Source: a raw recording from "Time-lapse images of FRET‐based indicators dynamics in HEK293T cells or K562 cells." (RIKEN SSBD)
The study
Clustered protocadherins are cell-surface adhesion proteins involved in neuronal self-recognition. Two separately transfected populations of live human HEK293T cells were mixed and imaged 24 h later. One expresses mouse protocadherin γB2 with the FRET donor mTurquoise2 in extracellular domain EC1; the other expresses a chimera (γB2 with EC2-EC3 from γA3) with the acceptor Venus in EC5. Both lack the intracellular domain and have optimized linkers.

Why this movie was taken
It is one of a collection comparing original with optimized linkers and matched with mismatched protocadherin pairs; here the two partners differ in EC2-EC3. Both panels show the same 27.6 x 7.2 µm field, one confocal plane: top, cyan, donor (405 nm excitation); bottom, yellow, acceptor excited directly at 515 nm, not a FRET channel. 60 frames, about 1.04 s apart, 0 to 61.2 s; no printed clock or scale bar (0.046 µm per pixel). Between frames 10 (9.3 s) and 11 (10.4 s), a 515 nm pulse was aimed at an undrawn 2.8 µm circle, centred about 76% from the left and 46% from the top of each panel. Donor brightening there would indicate FRET. Images are lightly smoothed and enlarged, with fixed contrast per channel and no drift or fading correction; the brightest acceptor pixels saturate.

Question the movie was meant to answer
Does bleaching Venus at this contact change the donor signal in the bleached spot?

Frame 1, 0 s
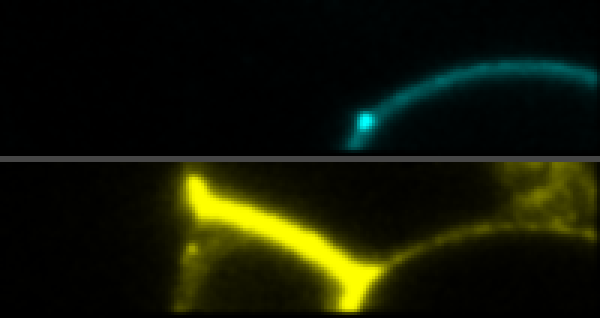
Clustered protocadherins let a cell test its neighbour's identity. In other work, matching molecules bind head-to-tail across the gap, EC1 facing EC4 and EC2 facing EC3 (PMC5106212), and a related γ protocadherin lacking its intracellular domain packs into ordered arrays at HEK293 contacts (PMC11830823). In that arrangement, mTurquoise2 in EC1 of one partner would probably lie near Venus in EC5 of the other, allowing FRET within about 10 nm. Here the chimera's EC2-EC3 come from γA3, so pairing with γB2 should be weak. Bleaching Venus tests this, since a quenched donor would brighten once its acceptor is destroyed.

The system is at its pre-bleach baseline. One donor cell carries mTurquoise2 along its curved membrane, while its interior is dark in both channels. An acceptor cell lies against that arc, its Venus forming only a faint line there, about as dim as the free edge of the second, lower acceptor cell; the mottled signal behind it is probably chimera in the ER or secretory pathway. Venus is instead packed into a saturated band, probably where the two acceptor cells meet and identical chimeras bind. At the three-cell junction, marked by a bright donor punctum, the band bends into a short branch running beside the donor membrane. There the lower acceptor cell probably faces the donor cell, with Venus at least three to four times brighter than on the arc. The faint arc, where the pulse will land, fits mismatch, but the Venus-rich branch means it may not represent every mixed contact, and co-localization cannot show FRET.

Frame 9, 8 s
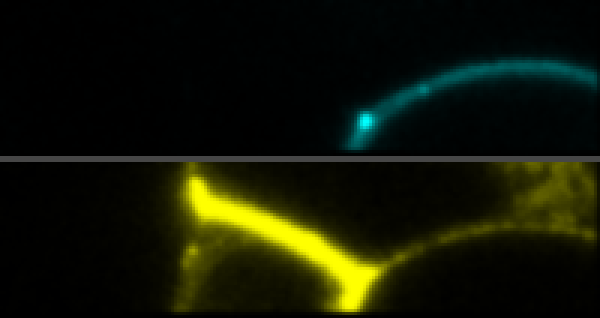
The mixed contact holds steady before the pulse, while a small γB2-rich object shifts along the donor membrane. A faint mTurquoise2 spot stands at the edge of the planned bleach site at 2 s, moves about 0.4 µm away from it by 3 s as it sharpens, and then stays nearly still to 8 s, between the large punctum and the target. A weaker bright patch inside the target at 0 s may be the same object. It is probably a vesicle carrying γB2 beneath the membrane, though a mobile surface cluster is possible; no matching Venus spot forms there, which gives no support to a new complex with the chimera. It now rests only a few tenths of a micrometre outside the circle, so any drift back could mimic donor brightening.

The rest of the donor arc keeps its intensity. Venus stays packed in the band between acceptor cells, as expected of a stable adhesive zone, and faint on the mixed arc. The intracellular Venus mottling rearranges slightly, consistent with ER or secretory membranes. Venus on the arc also dims by several per cent, probably from imaging fade, without a matching donor rise.

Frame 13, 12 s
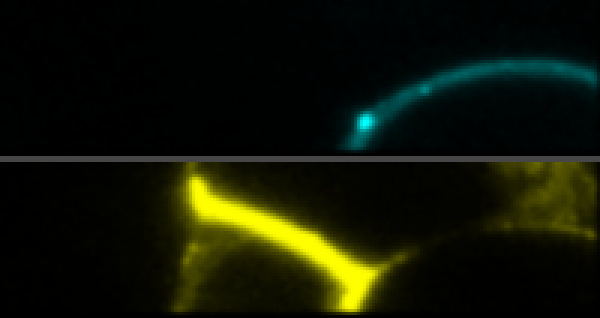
The pulse has destroyed most of the Venus on the acceptor cell's membrane at the target, and the donor facing it has not responded. By 10 s only about 14% of the Venus remains there: a stretch of nearly 3 µm is almost dark and partial loss extends over about 4.5 µm, while Venus survives farther along the arc and in the band between acceptor cells. The mTurquoise2 arc runs unbroken through the same place, so the chimera was photobleached where it sat, without the two membranes visibly separating.

If many γB2 donors had been quenched by Venus, they should have brightened at once; instead the arc in the target stays level to within about 2% across the pulse, and the small punctum outside the circle has neither moved appreciably nor flared. That fits few trans pairs with the mismatched chimera. However, Venus was already sparse here, so a very small unquenched fraction could be missed.

By 12 s the Venus line has regained a few per cent of its original signal, nearly evenly across the gap. So quick a return is as likely to be Venus molecules leaving a reversible dark state as unbleached chimera diffusing in.

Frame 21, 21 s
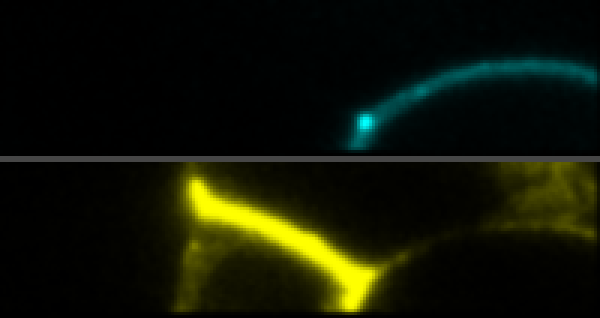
A little Venus has returned to the bleached stretch, and the donor still shows no response. The signal there has risen only from about 14% of its original level just after the pulse to about 20% by 21 s, as a very dim line. The first few per cent came too fast and evenly to separate diffusion from reversible dark-state recovery of Venus; the slower part probably includes unbleached chimera entering from the neighbouring membrane, as no Venus spots arrive from inside the cell. Most chimera has therefore not exchanged in ten seconds. Slow or restricted movement on this membrane is likely, but the cause is not shown: trans partners, cis assembly or membrane organization could all hold it.

The mTurquoise2 arc stays level at the target, so neither the loss of Venus nor its small return measurably changes the donor, again fitting little FRET. The small donor punctum creeps back a few tenths of a micrometre toward the target until about 18 s, then loses about half its brightness at 19-21 s while staying visible and shifting slightly away. It probably moved partly out of the focal plane, and it adds no false brightening. The band between acceptor cells holds its shape, though saturation could hide exchange there.

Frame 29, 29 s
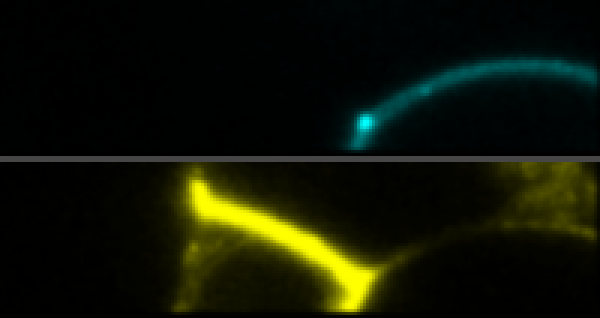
Chimera exchange on the bleached membrane is now very slow, and the facing γB2 donor still does not react. The dim Venus line across the gap gains only a couple of per cent of its original signal from 21 to 29 s. On the short flank toward the three-cell junction, a brighter Venus bead dims until it barely stands out by 29 s, but it stays in place. Local mixing or focus could soften it, and general Venus fading, also seen in the intracellular mottling and the soft edges of the band, contributes and masks some recovery.

The mTurquoise2 arc in the target stays level, again giving no sign of appreciable FRET. The small donor punctum sharpens again from about 25 s, at nearly the same place it held before dimming, about 0.3 µm outside the target's edge. A vesicle or cluster shifting in focus explains that better than γB2 dispersing and gathering again. Its blur could reach the circle's edge, but it did not raise the donor signal measured there.

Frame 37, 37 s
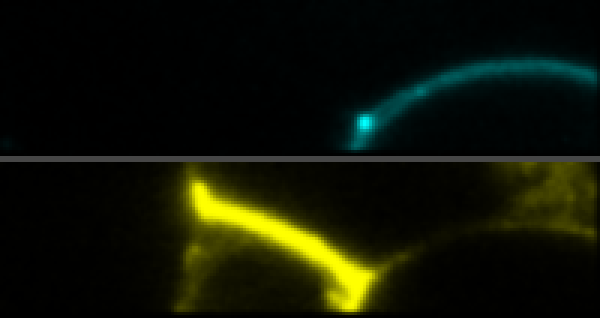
The mixed contact has settled. Chimera recovery on the bleached membrane has nearly stopped even after allowing for general Venus fading, at roughly a quarter of the original signal, and the facing γB2 donor arc remains level. Nearly 30 s after the pulse there is still no unquenching, which fits few FRET-competent pairs across this mismatched contact, although sparse Venus limits sensitivity. The small donor punctum flickers and by 37 s sits about 0.3 µm farther from the target. This back-and-forth suggests local jiggling or focus shifts rather than directed transport.

The clearest change is at the Venus-rich branch beside the donor cell. A bulge at 31 s resolves by 32 s into a short Venus-rich hook projecting from the branch into the lower acceptor cell's side, with a darker cleft between them that persists. Because this branch lies along the donor membrane, it is probably the lower acceptor cell's boundary with the donor cell rather than purely acceptor-acceptor contact. The membrane may be folding there, or chimera-rich material may be beginning to be internalized; a slight focus change could also expose an existing fold. The hook stays joined to the branch, so internalization is not shown.

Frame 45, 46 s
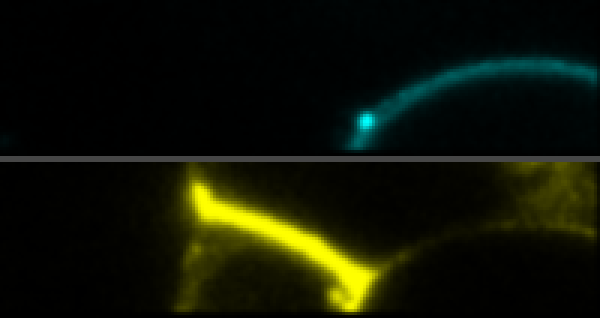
The mixed contact remains at its post-bleach plateau. The γB2 donor arc facing the bleached chimera stays level through 46 s, about 36 s after the pulse, while the Venus line there remains continuous but dim. The membrane has therefore had ample time to reveal slow unquenching or renewed quenching and shows neither, which still fits few FRET-competent pairs.

The small mTurquoise2 punctum stays outside the target until 45 s, then drops out within about a second, leaving a plain arc at 46 s. The dimming near 20 s was only partial, so this is a different and sharper loss. So abrupt a loss fits a vesicle leaving the focal plane better than γB2 spreading gradually, and the neighbouring arc does not brighten as it goes; vesicle fusion cannot be excluded.

At the branch beside the donor cell, the lower acceptor cell's chimera-rich hook persists and becomes rounder and more curled by 46 s, its cleft still open. A fold, a tubule seen in section or a vesicle against the membrane could all look like this. Nothing has visibly detached. The acceptor-acceptor band otherwise holds its shape, as expected of a stable adhesive zone.

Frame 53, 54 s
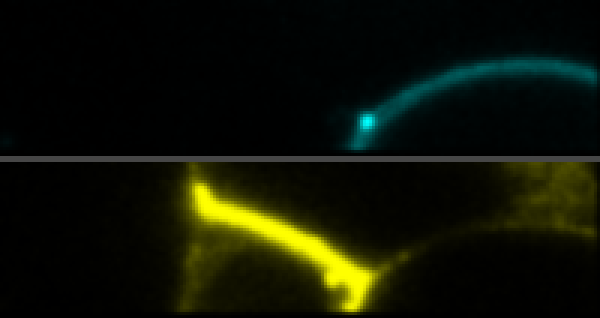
The lower acceptor cell is moving chimera-rich membrane from its donor-side boundary toward its contact with the other acceptor cell. The hook's rounded tip dims briefly at 47-48 s, then sharpens into a compact spot that travels about 0.7-0.8 µm toward the band by 54 s, roughly 0.1 µm per second, while its link to the branch beside the donor weakens. It ends as a side knob joined to the band, with the cleft now open below it; its brightening partly reflects overlap with the band's glow. A fixed fold no longer fits: this is probably a vesicle moving against the contact, or the tip of a mobile tubule or ruffle. Movement toward the band gives no support to inward endocytosis, but one plane cannot show whether the knob fused with it or merely overlaps it.

At the mixed contact, the γB2 arc stays level about 44 s after the pulse, and the bleached Venus line remains dim. The small mTurquoise2 punctum has not reappeared, so departure or fusion is possible, though loss of focus still fits. Its absence leaves a cleaner donor baseline, still without unquenching. The Venus bead on the neighbouring flank, present in place since the start, stands out again; it lies outside the target and has no donor counterpart.

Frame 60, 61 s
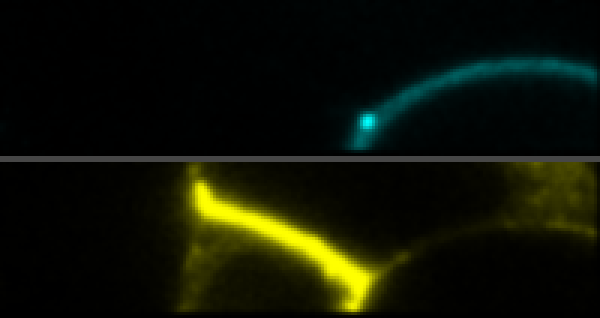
The lower acceptor cell's chimera-rich knob appears to merge with the acceptor-acceptor contact. The knob backs slightly away and is distinct at 56 s, still just resolved at 57 s, then flattens against the band from 58 s, leaving only a low shoulder by 61 s. A vesicle fusing, a tubule or ruffle collapsing onto the contact, or movement out of the plane would look the same, and saturation hides whether the band gained chimera. No piece is seen moving into the cell, so endocytosis remains unsupported.

At the mixed contact, γB2 on the donor arc shows no rise to the end, about 51 s after the pulse, only a few per cent of slow fading, and the bleached Venus line is still dim and far from recovered. The small mTurquoise2 punctum does not return, while the large one persists. Bleaching Venus therefore caused no detectable donor brightening; a prompt rise of more than about 3-4% would have been noticed. In two matched γB2 pairs from the same collection, the same pulse raised the donor by about 28% and 48%, so the assay can detect binding. The difference fits weak trans pairing across mismatched EC2-EC3, though sparse Venus at this contact could conceal a small FRET fraction.

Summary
Clustered protocadherins bind matching molecules on neighbouring cells and build dense contact zones. Here γB2 on a donor cell faces a γA3 EC2-EC3 chimera, so pairing should be weak. At 0-9 s, Venus-tagged chimera was packed into the probable acceptor-acceptor contact and a short branch beside the donor cell, but was only a faint line at the donor contact chosen for bleaching. The pulse removed about 86% of the Venus there by 10.4 s, while the γB2 arc stayed continuous. Venus crept up to about 20% of its original level by 21 s and about 24% by the end (27-30% after allowing for fading), so most chimera did not exchange. The facing mTurquoise2 signal did not rise. A small γB2 punctum near the target's edge by 2 s moved a few tenths of a micrometre, dimmed partly near 20 s and vanished abruptly at 46 s; a large one persisted. From about 32 s, a chimera-rich hook projected from the branch into the lower acceptor cell's side, moved toward the acceptor-acceptor band by 54 s and flattened against it by 61 s, probably a vesicle, tubule or ruffle.

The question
No: bleaching Venus did not detectably change mTurquoise2 in the target. The pulse worked (12 s against 0 s), yet the donor there changed by -0.5 ± 0.9% across it, or at most about +2% relative to unbleached arc, with no delayed rise at 29, 46 or 61 s. The same pulse raised the donor by about 28% and 48% in two matched γB2 movies and 20% in a matched chimera movie, so the assay works and the chimera can pair with itself; another γB2-chimera movie gave about +2%. This argues for few close pairs across mismatched EC2-EC3. The caveats are that Venus was sparse at this contact, so a FRET fraction of a few per cent could be missed, and that absence of FRET would not exclude binding in an unsuitable geometry.

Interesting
1. The branch beside the donor cell is at least three to four times richer in Venus than the bleached arc, although it too borders γB2 membrane and the large donor punctum sits at its top. Its Venus peak lies about 0.35 µm to the acceptor side. The enrichment is clear, its meaning uncertain: a Venus-rich mixed contact, or acceptor-acceptor membrane folded alongside, with some optical offset possible. Bleaching Venus there, with z-stacks and a surface label, would test this, and whether the dim arc represents all mixed contacts.

2. Only about a tenth of the original Venus signal came back to the bleached stretch in 50 s. The matched γB2 movies showed just the first few per cent, which appears within a second or two and may be reversible Venus darkening. Slow chimera movement is fairly well supported, its cause is not. FRAP at mixed, free and acceptor-acceptor membrane, plus whole-spot bleaching of fixed cells, would separate these.

3. The hook's movement, about 0.1 µm per second, suggests that membrane beside a dense contact remains mobile. The shape change is clear, the mechanism a guess. Three-dimensional imaging with a membrane dye, and actin or dynamin inhibition, could distinguish ruffle, tubule and vesicle.

